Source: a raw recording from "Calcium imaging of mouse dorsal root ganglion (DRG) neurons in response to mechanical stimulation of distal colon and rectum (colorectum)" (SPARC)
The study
The authors removed mouse colorectum with its spinal nerves and T12 to S1 DRGs, kept them in 32–34°C Krebs solution, and imaged ganglia while stimulating the attached colorectum mechanically (distension, mucosal shear) and then chemically. The collection was made to characterise the chemosensitivity of colorectal afferents and map where they lie in the DRGs.

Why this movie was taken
It is one of many recordings, not chosen for what it shows. It films the T13 DRG of mouse 20200612 (female, 20.1 weeks, zymosan group; the record does not explain the group). The file name indicates mucosal shear, fluid flow along the colorectal lining (20–30 ml/min in the record); onset times are not recorded. VGLUT2 sensory neurons express GCaMP6f (brighter when calcium rises); only a small share of them serve the colon. Top: widefield fluorescence, reduced in size. Bottom: the same field, aligned, showing each spot's rise over baseline relative to its surroundings (black none, white 4%), lightly smoothed in space and time. It hides field-wide changes; movement, focus shifts or debris can light it up, and rings or crescents are probably dust. 175 frames, 0 to 34.8 s, about 0.2 s apart; one frame in 12 was kept, so brief events may be missed. The record's pixel size and frame rate do not fit this file; scale unknown.

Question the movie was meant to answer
Do any neurons in this ganglion change their calcium signal during mucosal shear of the colorectum, and if so, where and when?

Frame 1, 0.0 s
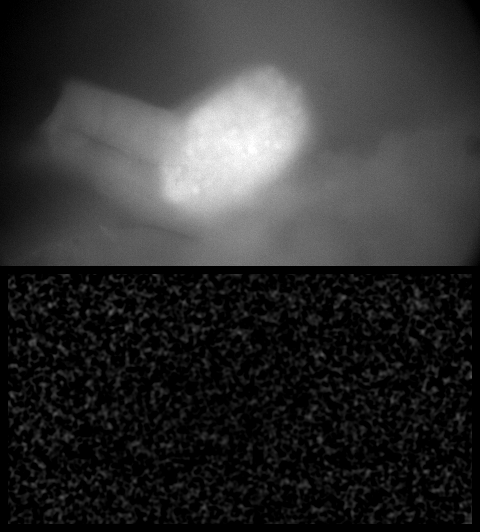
The T13 ganglion houses the cell bodies of sensory neurons whose axons split, one branch running out to peripheral tissue and the other toward the spinal cord. Here it is the bright oval, with a dimmer, paired nerve or root trunk leaving one side and ending abruptly, probably where it was cut from the cord. VGLUT2 neurons carry GCaMP6f, so packed somata and their overlapping out-of-focus light make the ganglion glow; a few brighter, rounded spots are probably individual cell bodies with more indicator or higher resting calcium, or simply nearer the focal plane.

Colorectal endings convert mechanical force into depolarisation through mechanically gated channels. If that triggers spikes, they travel to the ganglion and can invade the soma, where voltage-gated calcium channels open and GCaMP6f brightens within a fraction of a second, then fades over about 1 to 2 s in such somata [PMC6513768]. Mucosal shear should favour endings in or near the lining. In tracing from the mouse distal colon, T13 holds far fewer labelled neurons than L6 [PMC11263295], so any response would probably be sparse.

At present no neuron stands out as active: the relative-change map shows only speckle, somewhat weaker over the bright ganglion than over the dim surroundings, as photon noise would be. This resting glow therefore reports indicator content and baseline calcium, not firing. Whether flow has already begun is unknown.

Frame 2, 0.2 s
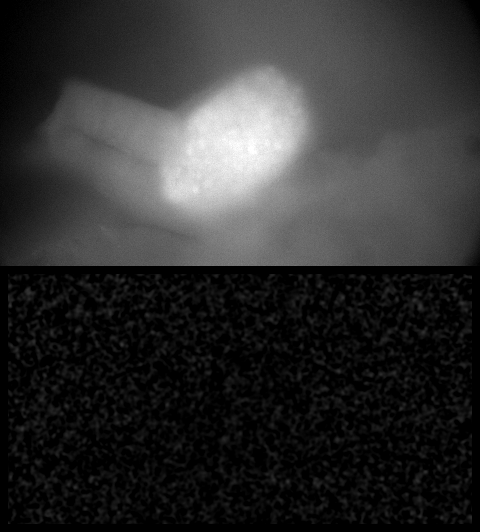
The ganglion's neurons stay quiet over this fifth of a second: no cell body brightens against its neighbours, and the rounded bright somata keep the same places and intensities. The faint speckle in the relative-change map rearranges and weakens everywhere at once, over the ganglion, the nerve trunk and the cell-free surroundings alike. That pattern belongs to camera noise, with the dimming probably due to the temporal smoothing having more frames to average, and not to a fall in calcium.

GCaMP6f can begin to report a burst of spikes within this interval, so a strongly firing soma near the focal plane would probably have started to emerge. A single spike, or activity in a deep cell blurred by the tissue above it, could still go unseen. The silence therefore fits either a colorectum not yet exposed to flow or one whose afferents project mostly to other ganglia; these frames cannot separate the two.

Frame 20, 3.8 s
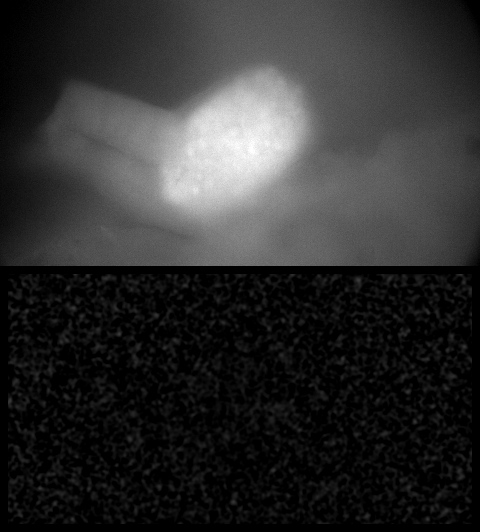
One neuron in the ganglion has probably fired three brief bouts. A soma-sized spot inside the oval, toward the long edge facing the underlying tissue, rises from 0.6 s, peaks at 0.8 to 1.0 s and has largely faded by 1.4 to 2.0 s; it then returns more weakly in the same place at 2.4 to 2.8 s and again at 3.2 to 3.4 s before subsiding by 3.8 s. The three rises coincide to within a small fraction of a soma's width, which noise would be unlikely to do, and no other cell body shows a matching change.

A few spikes invading the soma would open calcium channels. In colorectal DRG somata a single spike usually lifts GCaMP6f by more than 3%, with return to baseline in 1 to 2 s [PMC6513768]; bouts about a second apart would therefore partly overlap, as the second and third do here. The rise is only 1 to 2%, probably because out-of-focus light from neighbouring cells dilutes it. The ganglion lies almost still through the first two bouts, so movement is a poor explanation.

Intermittent firing could be ongoing activity or an afferent driven by flow; without the onset time, neither is favoured. A broader haze near the oval's opposite end is too weak to call a response.

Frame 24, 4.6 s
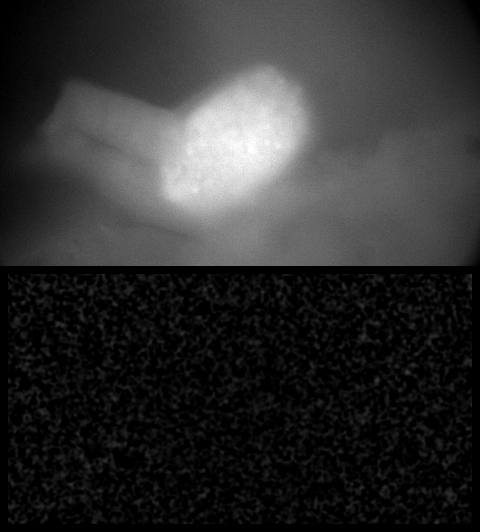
The ganglion's neurons are quiet again, but the preparation is disturbed. The candidate neuron toward the long edge has returned to baseline by 4.0 s and does not brighten again by 4.6 s, so the calcium from its last bout has been cleared and no detectable bout has followed.

The main change is shared by the whole field. From 3.6 to 4.2 s the ganglion dims by about 1.4% and the dim surroundings by 2 to 6%, recovering by 4.4 to 4.6 s, while the tissue jolts by a few hundredths of the ganglion's width or less. A fall in neuronal calcium could not darken the cell-free areas, so the dip probably comes from the light reaching the camera, and the jolt from handling, moving fluid or a tug through the attached nerve. Either offers a non-neural explanation for the diffuse haze that lingers to 4.0 s toward the end of the oval away from the nerve trunk and never resolves into a cell body. The somata keep their sharpness, so no lasting change in depth is evident.

The disturbance may mark an action on the rig, perhaps the approach of the stimulus, but nothing in the frames identifies it. No neuron responds to it within this interval.

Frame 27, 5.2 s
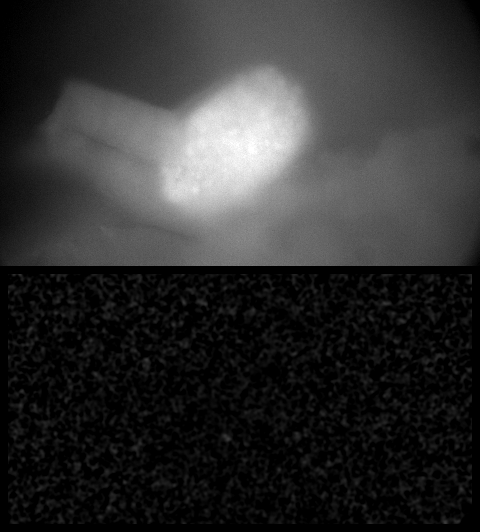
The candidate neuron toward the long edge has probably taken up calcium again. A soma-sized spot in that part of the ganglion is barely detectable at 4.8 s, clearest at 5.0 s and slightly fainter at 5.2 s, while no other cell body shows a comparable rise and fall. It lies where the earlier bouts lay, to within a small fraction of a soma's width. A quick rise is what a few spikes reaching the soma should produce in GCaMP6f, although temporal smoothing makes the true time course uncertain. This return, after more than a second of silence, strengthens the case for intermittent firing by one cell.

The signal is only about one percent, and fainter flecks appear outside the ganglion too, so one such peak would prove little; the repeated location is the better evidence. The tissue is still settling by a small amount after the jolt near 4 s, but that movement should alter brightness at this flat, bright part of the ganglion by less than a tenth of a percent, and the somata stay equally sharp. The same cell had already fired before that disturbance, so this bout need not be a response to it. Such isolated bouts could be ongoing activity and show no sustained drive from mucosal flow.

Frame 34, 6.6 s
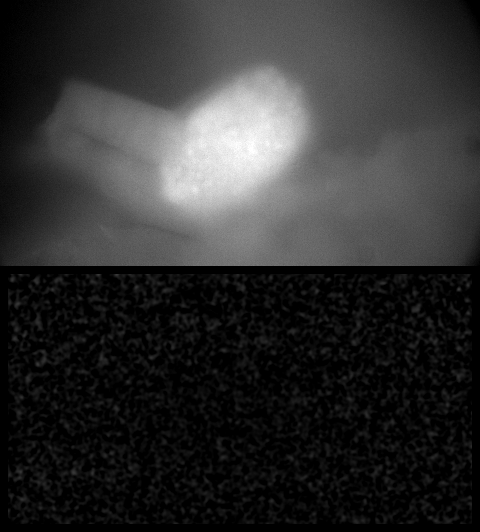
The ganglion's neurons fall quiet again, while the tissue begins to tremble. The candidate neuron toward the long edge drops back to the level of its neighbours by 5.4 to 5.6 s and does not brighten again through 6.6 s, and no other soma shows a rise that persists. If spikes caused its bout at 5.0 s, the calcium they admitted was small and quickly cleared.

From about 5.6 s the ganglion, almost still for the first 3.6 s, shifts slightly to and fro from frame to frame, by a few percent of a soma's width, mainly along one direction. Neuronal calcium cannot do this. A pulsing pump or moving fluid transmitted through the colorectum and its nerve is a likely cause, so flow may have started, but the frames cannot identify the source.

Photon noise is proportionally small in this bright tissue, so a sustained response in a superficial soma should stand out well. Its absence argues against strong, continuous firing in such cells during the first second of this motion. Deep or very brief activity could still be missed.

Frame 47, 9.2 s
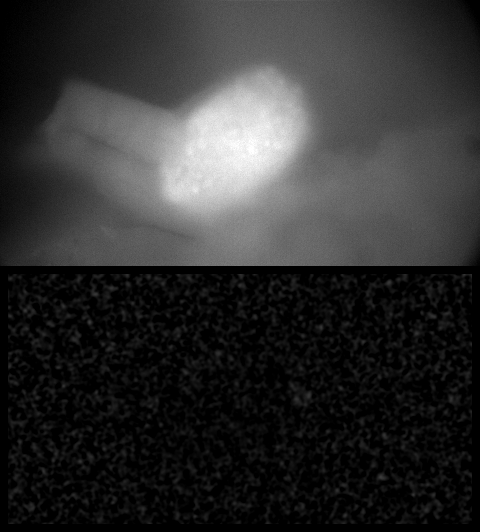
Most neurons stay quiet, but a weak local rise begins at the ganglion's margin, on the side facing the underlying tissue and toward the end away from the nerve trunk. A broad, diffuse patch is already slightly above its surroundings by 6.8 to 7.2 s, holds near that level to about 8 s, then strengthens to 9.2 s.

A sensory neuron at the ganglion's rim could be accumulating calcium as spikes arrive faster than it clears them. The patch looks broader than the compact, soma-sized spot seen earlier, which would suit a cell below the focal plane. Movement deserves suspicion here, because brightness falls steeply at the rim and the tissue is trembling slightly. However, those shifts are a few percent of a soma's width, and a sideways shift should light a strip along the edge and not one patch. The somata keep the same sharpness throughout, so a change of focus is not evident.

The rise starts about one second after the trembling began. If that motion comes from fluid driven through the colorectum, this cell could be responding to it; a single slow rise cannot show that. The signal is still well under one percent, so its persistence or growth will matter.

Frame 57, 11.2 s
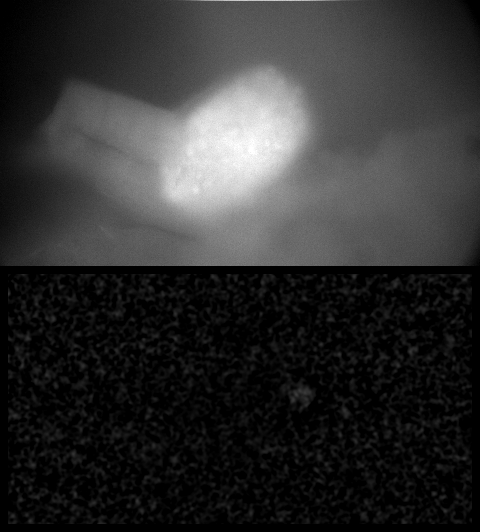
A neuron at the ganglion's rim, toward the end away from the nerve trunk, is probably accumulating calcium. The weak patch noted there at 9.2 s stays in place in every frame and gradually becomes brighter, reaching little more than one percent by 11.2 s. It thus passes the test of persistence and growth.

GCaMP6f reports a single spike or burst as a quick rise and a decay over 1 to 2 s in such somata [PMC6513768], so a climb lasting several seconds suggests repeated spikes bringing calcium in faster than the soma pumps it out. The patch is about twice as wide as the compact spot seen earlier, which would suit a deep cell blurred by overlying tissue, or a few neighbouring cells.

Movement is now a weak rival. The trembling of the tissue could alter brightness at this steep rim by only about 0.2%, far less than the rise, the somata keep their sharpness, and no comparable patch appears elsewhere along the edge. A slow, strictly local shift of the rim remains possible. Whether mucosal flow drives the rise is unknown.

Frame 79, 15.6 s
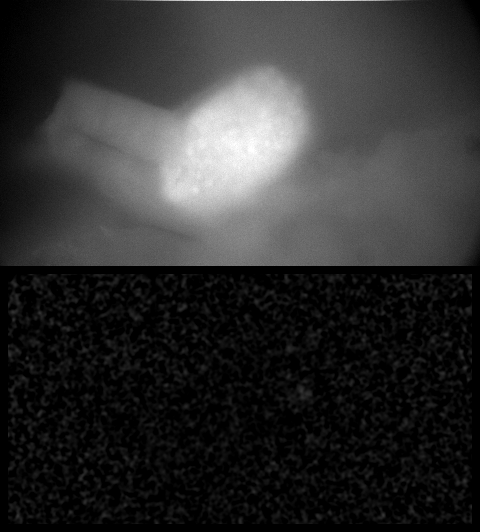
A second neuron probably fires briefly beside the rim patch. A compact, soma-sized spot appears just inside the ganglion from it at about 11.2 s, peaks at 11.8 s near one percent, lingers weakly to 13.2 s and is gone by 13.6 s. Its quick rise and its fade over about 1.5 s are close to what a short burst should give in DRG somata, where GCaMP6f needs 1 to 2 s to return to baseline [PMC6513768]. Lying against the patch, it makes the patch look broader for that time, but it rises and ends independently.

The rim patch itself holds a plateau until about 14.4 s, then declines and is faint, though still present, at 15.6 s. If a deep neuron is responsible, spikes probably kept replacing the calcium being cleared for several seconds, then slowed or stopped; the decline over 1 to 2 s is about as fast as the indicator and clearance allow.

The slow rise and plateau, with no abrupt onset, leave some room for local drift at the steep rim, but the measured movement of the ganglion is too small to produce it. The candidate toward the long edge stays silent. Two neighbouring sites were thus active during the trembling of the tissue; neither can be tied to mucosal flow.

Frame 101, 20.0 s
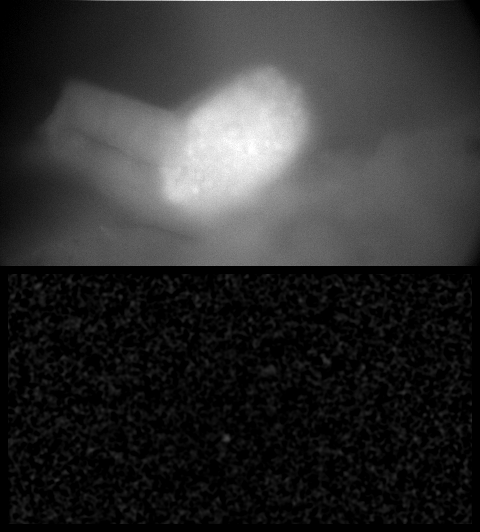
The neuron inside the ganglion toward the long edge has probably fired another bout. After a faint flicker near 17.8 s, a soma-sized spot is clear there from 18.8 s, shows two crests near 19.0 and 19.7 s, and is weaker but still compact at 20.0 s. Its position matches the earlier candidate to within a small fraction of a soma's width, so the same cell, silent since about 5.4 s, is firing again. The signal lasts more than a second with little decline between its crests, which suits a train of spikes renewing the calcium as it is cleared.

The somata stay equally sharp and the ganglion shows only its slight trembling, so neither focus nor movement explains the spot, and the other sharp cell bodies show no comparable rise. That favours calcium in this one cell.

A second, fainter rise is under way in the half away from the nerve trunk: from about 17.8 s a soma-sized site there sits slightly above its surroundings, at about half a percent by 19.8 s, too weak to count alone. The broad patch at the rim has gone by 16.4 s and does not return; its source is probably a deep cell but is unresolved. Bouts separated by many seconds could be ongoing activity or weak drive from flow, and nothing here ties them to mucosal shear.

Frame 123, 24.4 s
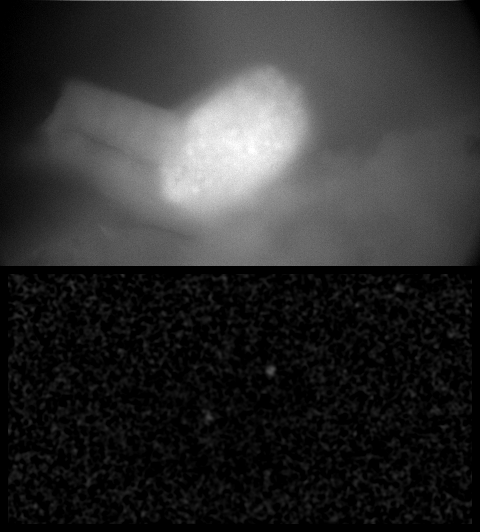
A second neuron has probably started firing strongly, and it holds its calcium up longer than the long-edge candidate did. A compact, soma-sized spot inside the ganglion, in the half away from the nerve trunk, climbs from 22.2 s, peaks near 23.2 to 23.4 s and is still strong at 24.4 s. It reaches one to two percent, among the clearest local signals so far. The faint rise at exactly this place around 20 s persists to about 21 s, so it was probably a weaker bout of the same cell. In DRG somata GCaMP6f fades over 1 to 2 s after a single spike [PMC6513768]; a signal held for about two seconds with little decline therefore suggests that continuing spikes replace the calcium being cleared.

The somata keep their sharpness and the spot stays small and fixed, which favours calcium over a focus shift. A third neuron, nearer the nerve trunk, is joining in: a fainter spot appears there at about 23.4 s and persists, strengthening to 24.4 s. The long-edge candidate has been silent since 20.6 s. Cells active at different times could reflect mucosal flow reaching different endings or independent ongoing activity.

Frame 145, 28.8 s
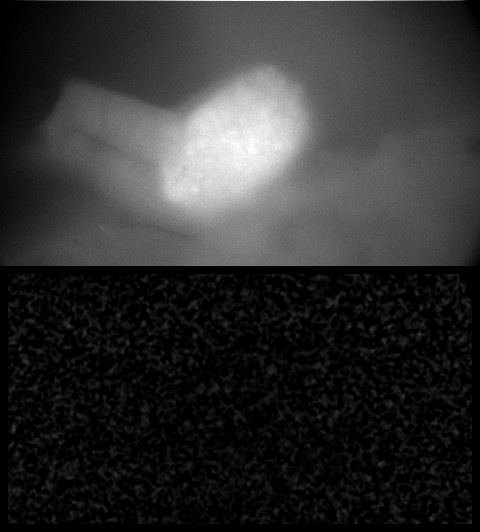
Two neurons inside the ganglion have probably been firing over the same few seconds, and both now fall quiet. The spot nearer the nerve trunk strengthens to a peak at 25.4 s; the earlier cell in the opposite half holds its plateau to about 26.2 s. Both decline between about 26.4 and 28.6 s. By 28.8 s the trunk-side spot is lost in the speckle and the other is only just detectable.

Signals lasting 5 to 6 s outlive the 1 to 2 s fade of GCaMP6f after a single spike in such somata [PMC6513768], so repeated spikes probably kept admitting calcium, then slowed or stopped while the somata cleared it. Both spots stay compact, the somata keep their sharpness, and the movement of the tissue is far too small to dim them, so the decline is probably a real fall in calcium.

The fine trembling of the ganglion, present since about 5.6 s, also stops near 27.0 s, and the tissue settles slightly to one side. If it came from the pump or flow, the flow ended while both cells were fading. Their decline had already begun, and they had started about 17 s into the trembling, so the link is suggestive at most. Two afferents sharing one stimulus, or coincidence, both fit; a response to shear is not established.

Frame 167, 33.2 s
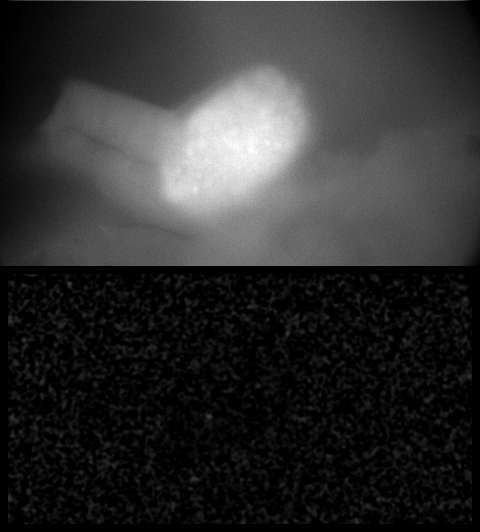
The ganglion stays quiet for most of this interval, then the neuron nearer the nerve trunk starts to take up calcium again. The cell in the opposite half finishes fading by about 29.6 s and does not recover, so whatever drove it was not sustained. A compact, soma-sized spot becomes detectable near the trunk at about 32.2 s and is clearer at 33.2 s, at somewhat under one percent. It coincides with the site active from 23.4 to 28.6 s to within about a tenth of a soma's width, so it is very probably the same neuron.

A few spikes are probably reopening its calcium channels after about three seconds of silence. The somata keep their sharpness and the tissue has lain almost still since about 27 s, so neither focus nor movement accounts for the return. If the trembling that stopped then was produced by flow, this bout began some five seconds after flow ended, which would favour ongoing or after-discharge activity over direct drive by shear. That premise is a guess, because nothing in the recording marks the stimulus.

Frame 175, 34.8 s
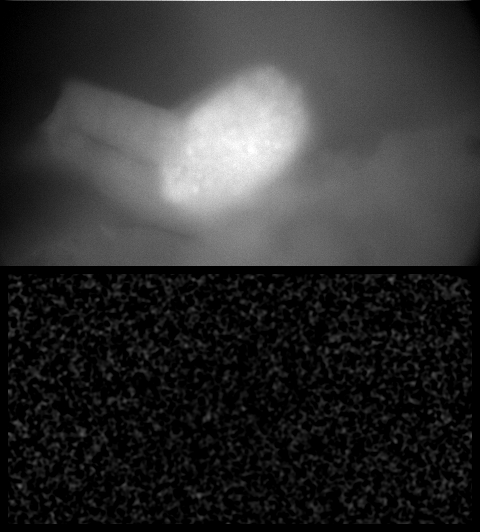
The neuron in the half nearer the nerve trunk has probably kept firing: its soma-sized spot stays in place from 33.2 s, strengthens gradually to about one percent and is clearest from 34.2 to 34.6 s, so it meets the test of persistence. With its first clear trace near 32.2 s, the rise spans more than 2 s, whereas one spike or burst would lift GCaMP6f quickly and then let it fade. Repeated spikes are therefore probably admitting calcium faster than the soma clears it. No other cell body rises with it, the somata stay equally sharp, and the tissue is almost still, which argues against a focus shift or movement. At 34.8 s the spot nearly merges with speckle that has grown across the field, probably because smoothing has fewer frames to average at the recording's end, so this is not evidence that firing stopped.

Over the movie, a few scattered neurons probably show small, intermittent calcium rises, some before the tissue began to tremble near 5.6 s and this one after the trembling ended near 27 s. Without the flow timing, they cannot be told apart from ongoing activity.

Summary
Colorectal afferents have their cell bodies in ganglia such as T13. When force on their endings triggers spikes that reach the soma, calcium enters through voltage-gated channels and GCaMP6f brightens, then dims over 1 to 2 s as calcium is cleared [PMC6513768].

Most of this ganglion stayed quiet. Three compact, soma-sized spots gave the clearest activity. A neuron toward the long edge facing the underlying tissue fired briefly at 0.8, 2.6, 3.3 and 5.0 s and again, in the same place, at 18.6–20.2 s. One in the half away from the trunk rose weakly at 17.8–21 s, then strongly from 22.2 s. One nearer the trunk rose from 23.4 s, peaking at 25.4 s. The last two declined together between 26.4 and 28.6 s. The trunk-side cell rose again from 32.2 s to the end. A broader rim patch grew from about 6.8 s, held a plateau to 14.4 s and was gone by 16.4 s; a weaker, compact neuron beside it flared at 11.4–13.2 s. Rises were about 1–2%.

The somata stayed in focus. The field dimmed and jolted at 3.6–4.4 s, and the tissue trembled slightly from about 5.6 to 27 s.

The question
Partly. Calcium very probably rose in at least three neurons inside the ganglion: the long-edge cell (0.6–5.4 and 18.6–20.2 s), the cell away from the trunk (22.2–29 s) and the trunk-side cell (23.4–28.6 and 32.2–34.8 s). The cell beside the rim (11.4–13.2 s) is weaker evidence. The rim patch (6.8–16.2 s) is probably a deep neuron: the tissue's movement could change brightness there by only about 0.2%.

The movie does not show that shear caused any rise. The trembling may mark the flow: another T13 shear recording from this mouse trembles for a similar 22 s (9–31 s). If so, flow ran from roughly 5 to 27 s, the long-edge cell was active before it and fell silent as it began, the two strongest rises started about 17 s into it, and the trunk-side cell rose again after it. That pattern fits ongoing activity at least as well as drive by shear. Colonic projection is unproven, and brief or deep activity could have been missed.

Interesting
1. The long-edge neuron also fired in a recording of this ganglion, in the same focal plane, that was probably made during distension. There it rose at 22.4 s, while the tissue lay still about 2.8 s after it had shifted at an apparent pressure step, and continued after the tissue shifted back. The cell is therefore truly active, but its bouts are not locked to either stimulus; it may be a spontaneously active neuron, or a colonic afferent with delayed firing. Confidence in the activity is high, in the cause low. Test: long recordings with no stimulus, then nerve block by lidocaine or tetrodotoxin (some afferents resist the latter).

2. Two separated neurons started about a second apart, some 17 s into the trembling, and declined as it ended. They might share a stimulus, such as late-developing flow effects or a colonic contraction, or this may be coincidence; the trunk-side cell's second rise after the trembling argues against simple drive. Neither site was active in the other three T13 recordings examined, two of which were focused at another depth. Confidence is low. Test: record flow, pressure and colon movement over repeated trials, with retrograde tracing from the colorectum.

3. The rim patch rose within about a second of the trembling and lasted some 9 s, slower and about twice as broad as the compact spots. It could be a deep afferent responding to early flow and adapting, several neighbours, or local drift. Confidence in a neural source is moderate, in a flow response low. Test: confocal or two-photon imaging with a calcium-insensitive reference fluorophore and repeated, timed flow.

